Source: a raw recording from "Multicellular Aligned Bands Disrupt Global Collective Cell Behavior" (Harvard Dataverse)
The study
The authors confine primary pig aortic valve interstitial cells to circular collagen islands, nominally 400 µm across, printed on soft (~20 kPa) polyacrylamide gels, and study how the cells organise and behave as a group over days.

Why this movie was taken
It is one of several islands imaged daily with calcium depleted by 1 mM EDTA, from 24 h or 48 h after seeding; this one is in the 24 h group. EDTA binds calcium, which cadherin cell-cell junctions need (general knowledge). Addition is inferred to come just after frame 1 and lasts to the end, so frame 1 would be before treatment. Cell type, dose and group come from the paper or the authors' slides, as the files are unlabelled. Grey is 20x phase contrast, with no fluorescent marker; 0.70 µm per pixel, field 694 µm. Four frames: 0, 23.9, 47.1 and 70.8 h (culture days 1-4; day 1 is about 24 h after seeding). Single cells cannot be followed between frames. Focus, contrast and position vary between visits; frames are background-evened but not registered. There is no untreated island in this file.

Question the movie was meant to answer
What happens, if anything, to the cells' number, shape, contacts and arrangement on the island when calcium is depleted from 24 h after seeding?

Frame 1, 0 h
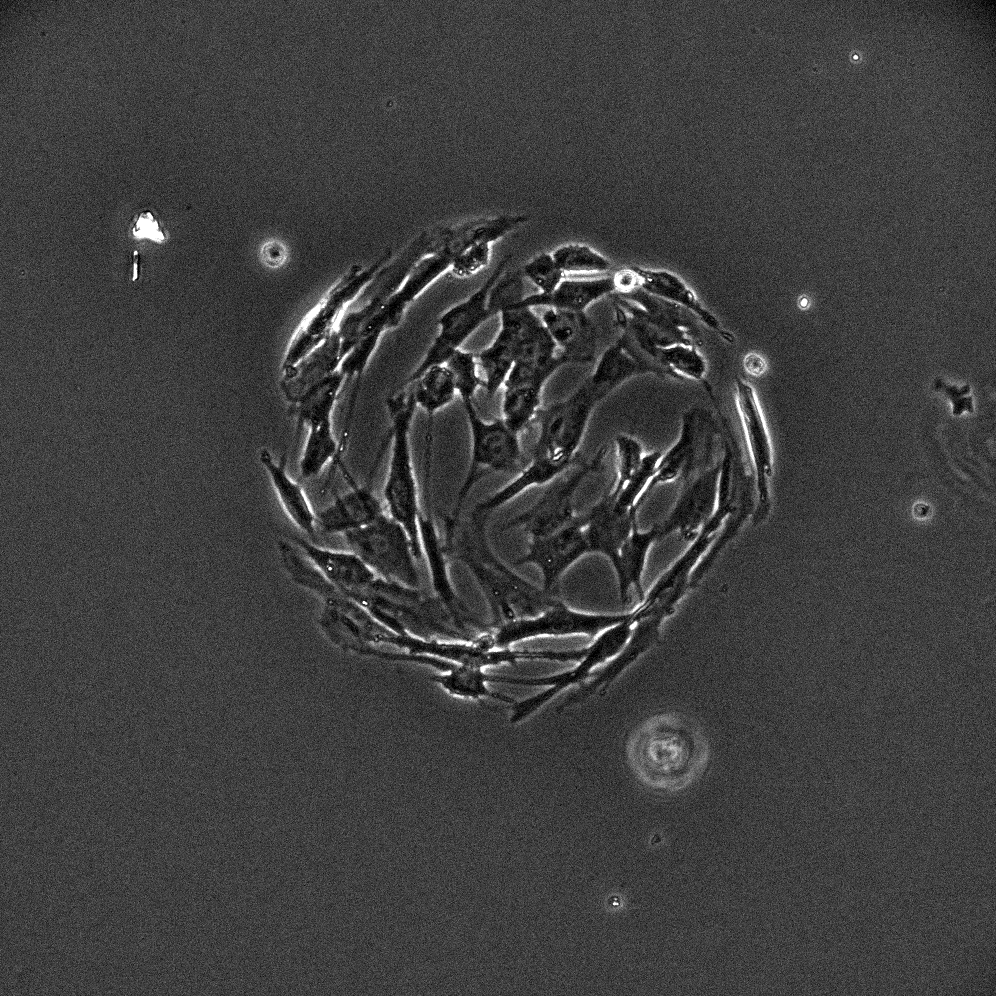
Valve interstitial cells are the fibroblast-like cells that maintain the aortic valve's matrix. Here they grip a collagen island through integrins and pull on it with actomyosin. The gel around the island offers them little to bind, so the collagen edge becomes their boundary. On circular patterns of similar size, weakly coupled 3T3 fibroblasts line up along the edge, whereas fibroblasts with strong cadherin contacts can turn to point outward or, on soft supports, condense toward the middle (PMC8478414). How firmly cadherins, which need extracellular calcium, couple neighbours may therefore shape the pattern.

About a day after seeding, presumably before EDTA, the cells are attached and well spread but have not closed into a sheet. Several dozen occupy an area about 350 µm across. Those at the rim are slender and curve along the edge, in places lying side by side, so the boundary already guides them. Interior cells are broader or star-shaped, point in mixed directions, and touch through bodies and thin processes around open patches of collagen. Phase contrast cannot show whether those touches are cadherin junctions. One rounded, bright cell on the rim may be dividing, loosely attached or dying; other rounded ones lie outside on the gel and probably never spread.

Depleting calcium tests whether this arrangement depends on cell-cell adhesion. EDTA also binds magnesium, which integrins use, so loss of grip on collagen would be a competing explanation for any retraction.

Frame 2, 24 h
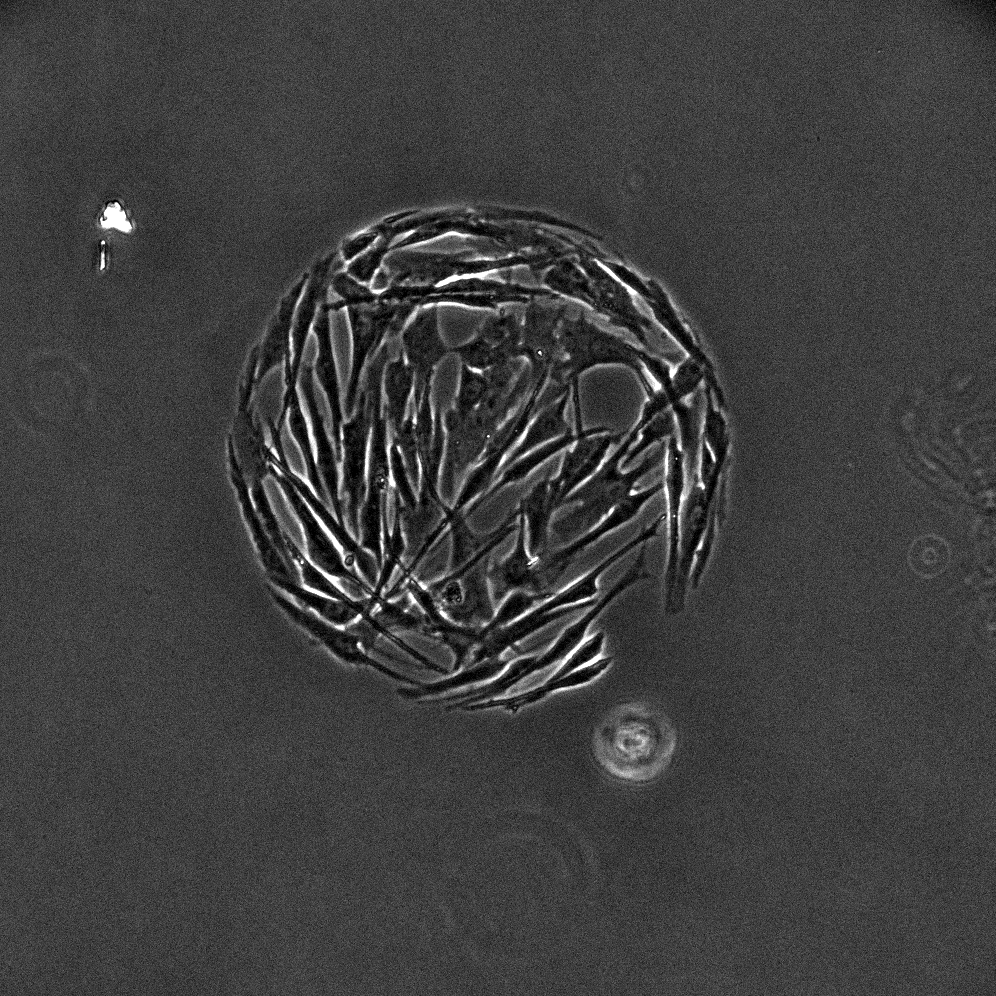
The cells have stayed attached, multiplied and elongated through about a day of presumed EDTA. The island keeps its roughly 350 µm footprint but holds visibly more cells, probably through division, although late settling could add some. Most are now thin spindles: they wrap the rim in nearly continuous layers, while interior cells form locally parallel groups. These converge tightly near one part of the rim and bend around a second, looser pole well round the edge from it, as expected when edge-following cells fill a disc. A few broad cells and open patches remain in the interior.

Crowding and edge guidance could align cells without strong cadherin junctions: in another fibroblast line on similar circles, chelating calcium with EGTA favoured edge-following without changing traction force (PMC8478414). Many cells here still touch or cross, with narrow gaps between them, so contact is not abolished. If the medium has the usual calcium of nearly 2 mM, 1 mM EDTA would only partly deplete it.

One rim segment that held side-by-side cells is now a bare notch roughly 50 µm wide. Those cells may have detached, migrated or been pulled away, or the collagen may have torn. Widespread loss of integrin grip looks unlikely. Without an untreated island, the elongation cannot be assigned to EDTA.

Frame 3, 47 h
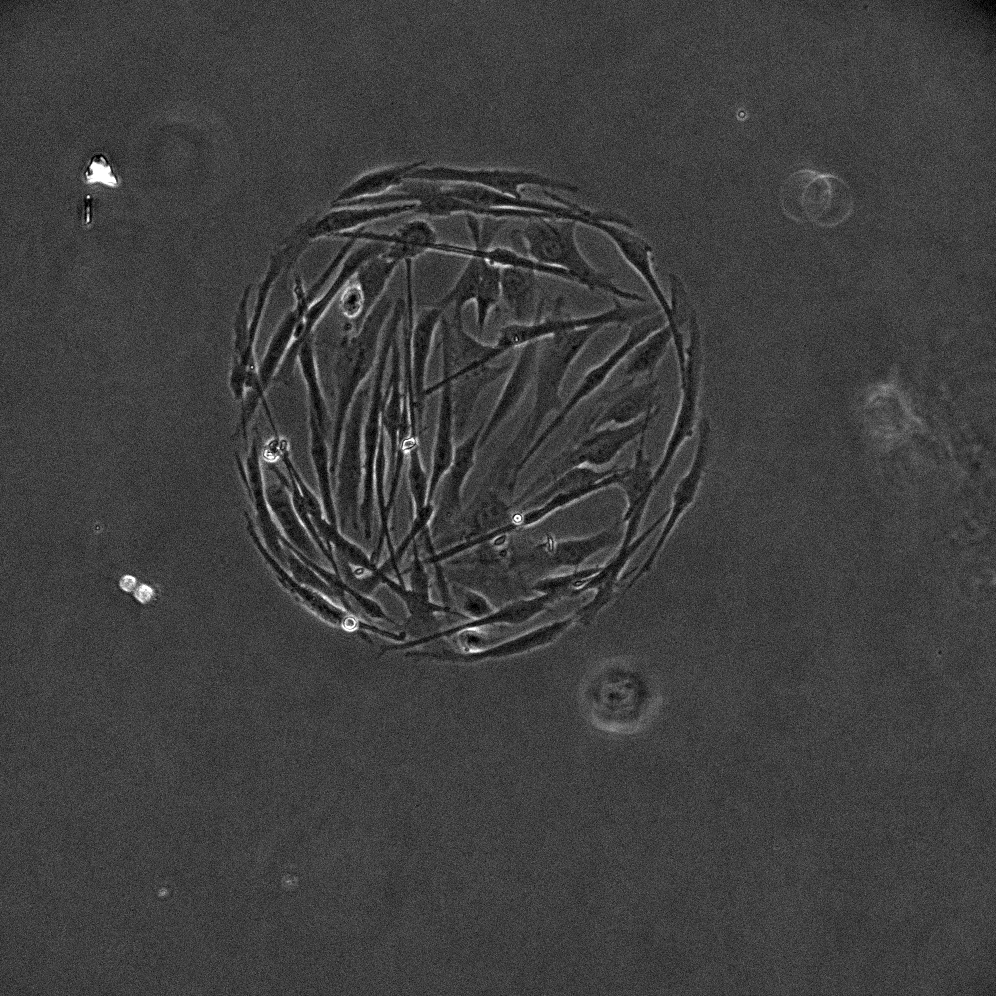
The cells have re-covered the gap at the rim and kept their spindle order through about two days of presumed EDTA. Long cells now curve across the former notch, making the ring nearly continuous. They probably migrated or spread in along the edge, so adhesive collagen most likely survived there; this weakens the torn-collagen explanation. Integrin grip and motility evidently still work.

Inside, spindles still run between two poles: the tight fan keeps its place beside the rim, and the second pole, now sharper and closer to the edge, gathers cells on another side of the island. Some cells are very slender, but much of the space between them is filled by pale, flat cells, some with visible nuclei. Separation has therefore increased only modestly, and cells still touch and cross. Weaker cadherin coupling could contribute, but so could cell loss or ongoing elongation.

Cell number shows no clear further gain, and the area covered by cell bodies is slightly lower at most, so the earlier growth has not obviously continued. More small, bright bodies and a few rounded cells lie on the layer, perhaps dying or dividing cells and debris. The footprint is nearly unchanged, arguing against collective retraction.

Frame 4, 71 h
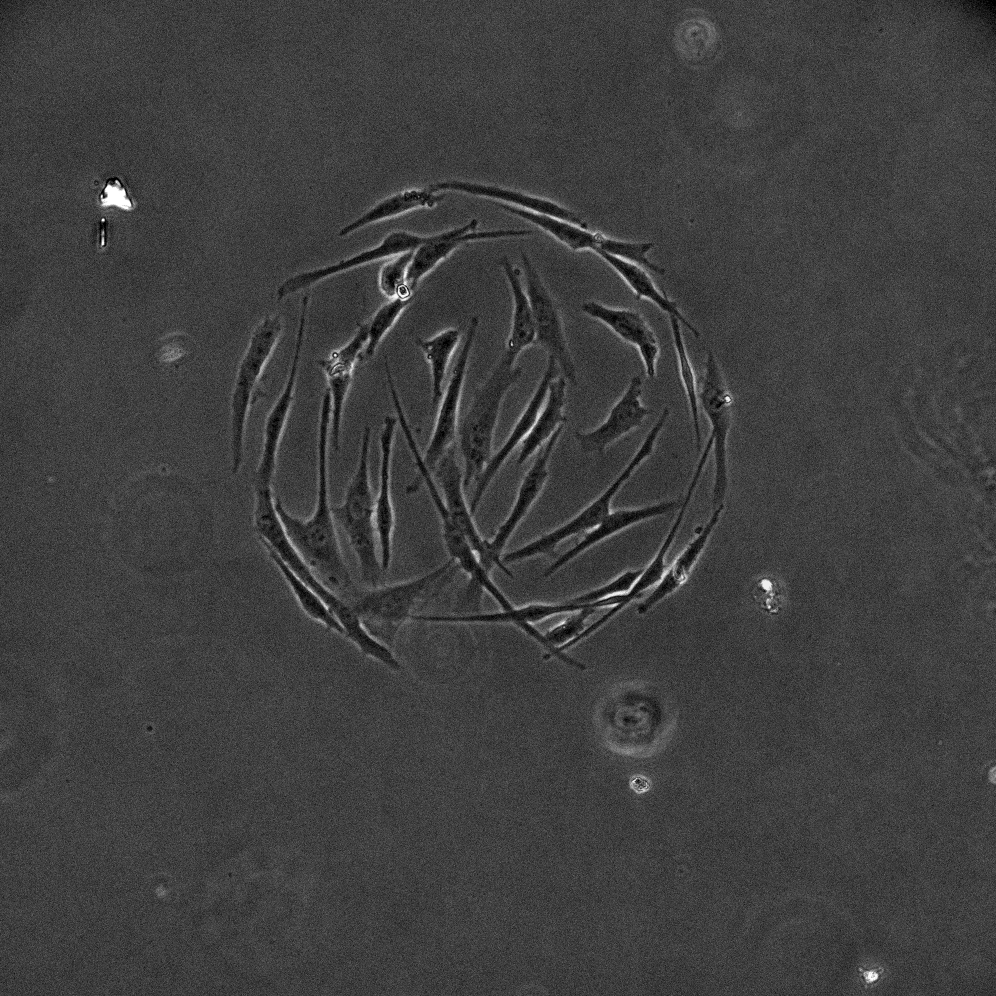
The island has lost cells: roughly 40 remain, clearly fewer than at 47 h, and the layered rim has thinned to mostly one or two cells with open gaps, the widest beside the pole where the fan converges. Wide bare spaces now separate many interior cells; the share of the island lying more than 7 µm from a cell body has risen from about 9% to about 24%. Phase contrast is similar to 47 h, so the loss is real, although a broad, very pale cell near that gap shows that a few flat cells could be overlooked. Cells probably detached or died, but daily frames missed their departure.

The survivors are still spread, mostly as spindles, with some shorter, angular cells. They follow the edge across the same roughly 350 µm footprint as closely as before, and the interior fan survives at lower density, though its second pole has shifted or blurred among so few cells. Edge guidance therefore persists without crowding, and the group has not contracted into a clump.

Weaker cadherin coupling could have let overlapping cells pull free, since fewer now cross, although pairs and end-to-end chains still touch. Failing integrin grip in some cells, loss of survival signals or chelation stress are equally possible. The loss came late, after growth under presumed EDTA, suggesting cumulative damage more than immediate junction failure. Without an untreated island, EDTA remains an unproven cause.

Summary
Valve interstitial cells grip the collagen island through integrins and pull with actomyosin. The collagen edge guides cells along the rim, and crowding probably passes alignment inward.

At 0 h, presumably before EDTA, slender cells curved along parts of the rim around broad or star-shaped, mixed-direction interior cells. By 24 h the island held more cells, mostly spindles, with a layered rim and an interior converging on two poles, one a tight fan, so growth and ordering continued under presumed EDTA. One rim segment was bare. By 47 h cells had re-covered it, showing working adhesion and motility; pale, flat cells filled much of the space between slender ones, and growth had apparently stopped. By 71 h about 40 cells remained, wide bare spaces separated them, and the rim was thin and broken. Survivors stayed spread and edge-aligned across the same roughly 350 µm footprint. The island therefore passed from growth and ordering to late cell loss, without collective contraction.

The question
Partly answered. Cell number rose by 24 h, showed no clear gain at 47 h, and fell clearly by 71 h. Cells changed from mixed shapes (0 h) to spindles (24 and 47 h), with some shorter, angular cells at 71 h. Contacts remained abundant at 24 h, loosened only modestly at 47 h and were much sparser at 71 h, though pairs and chains still touched. Rim alignment and the interior fan outlasted this loss. Three sister islands in the same group thinned on the same schedule, so the late loss is not peculiar to this one. Two islands given EDTA from 48 h were not thinned this way on the same culture day, after about 47 h of exposure; one had drawn its interior cells into a compact sheet. Culture age alone therefore does not explain the loss, but those islands are larger and probably came from another dish. The movie cannot assign these changes to calcium depletion: there is no untreated island, EDTA timing is inferred, junctions are unlabelled, and fewer contacts may simply reflect fewer cells.

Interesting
1. Interior cells converge on two poles. Edge-following cells filling a disc are expected to form two such alignment defects. One fan stays on the same side of the island from 24 to 71 h, while the other shifts, most of all once cells are lost. The two poles are clear at 24 and 47 h, less certain at 71 h; what holds the first in place is a guess. Orientation maps across many islands, with frequent imaging, would test whether it stays fixed as cells are replaced.

2. The rim notch at 24 h is filled by 47 h. Cells may have pulled a segment free, then neighbours migrated along surviving collagen. Refilling is clear; the mechanism is a guess. Hourly imaging with labelled collagen and traction measurements would separate detachment from matrix damage.

3. Loss thins both rim and interior, yet survivors stay spread. Individual death or detachment fits better than peeling of a connected sheet, with moderate confidence because departures were missed. In other patterned fibroblasts, calcium chelation with EGTA weakened cadherin contacts without changing traction (PMC8478414), so edge alignment without condensation would fit weak junctions, but that does not explain cell loss. Death markers, cadherin and integrin staining, untreated islands, calcium add-back and cadherin-blocking antibody could separate junction loss from chelation stress.

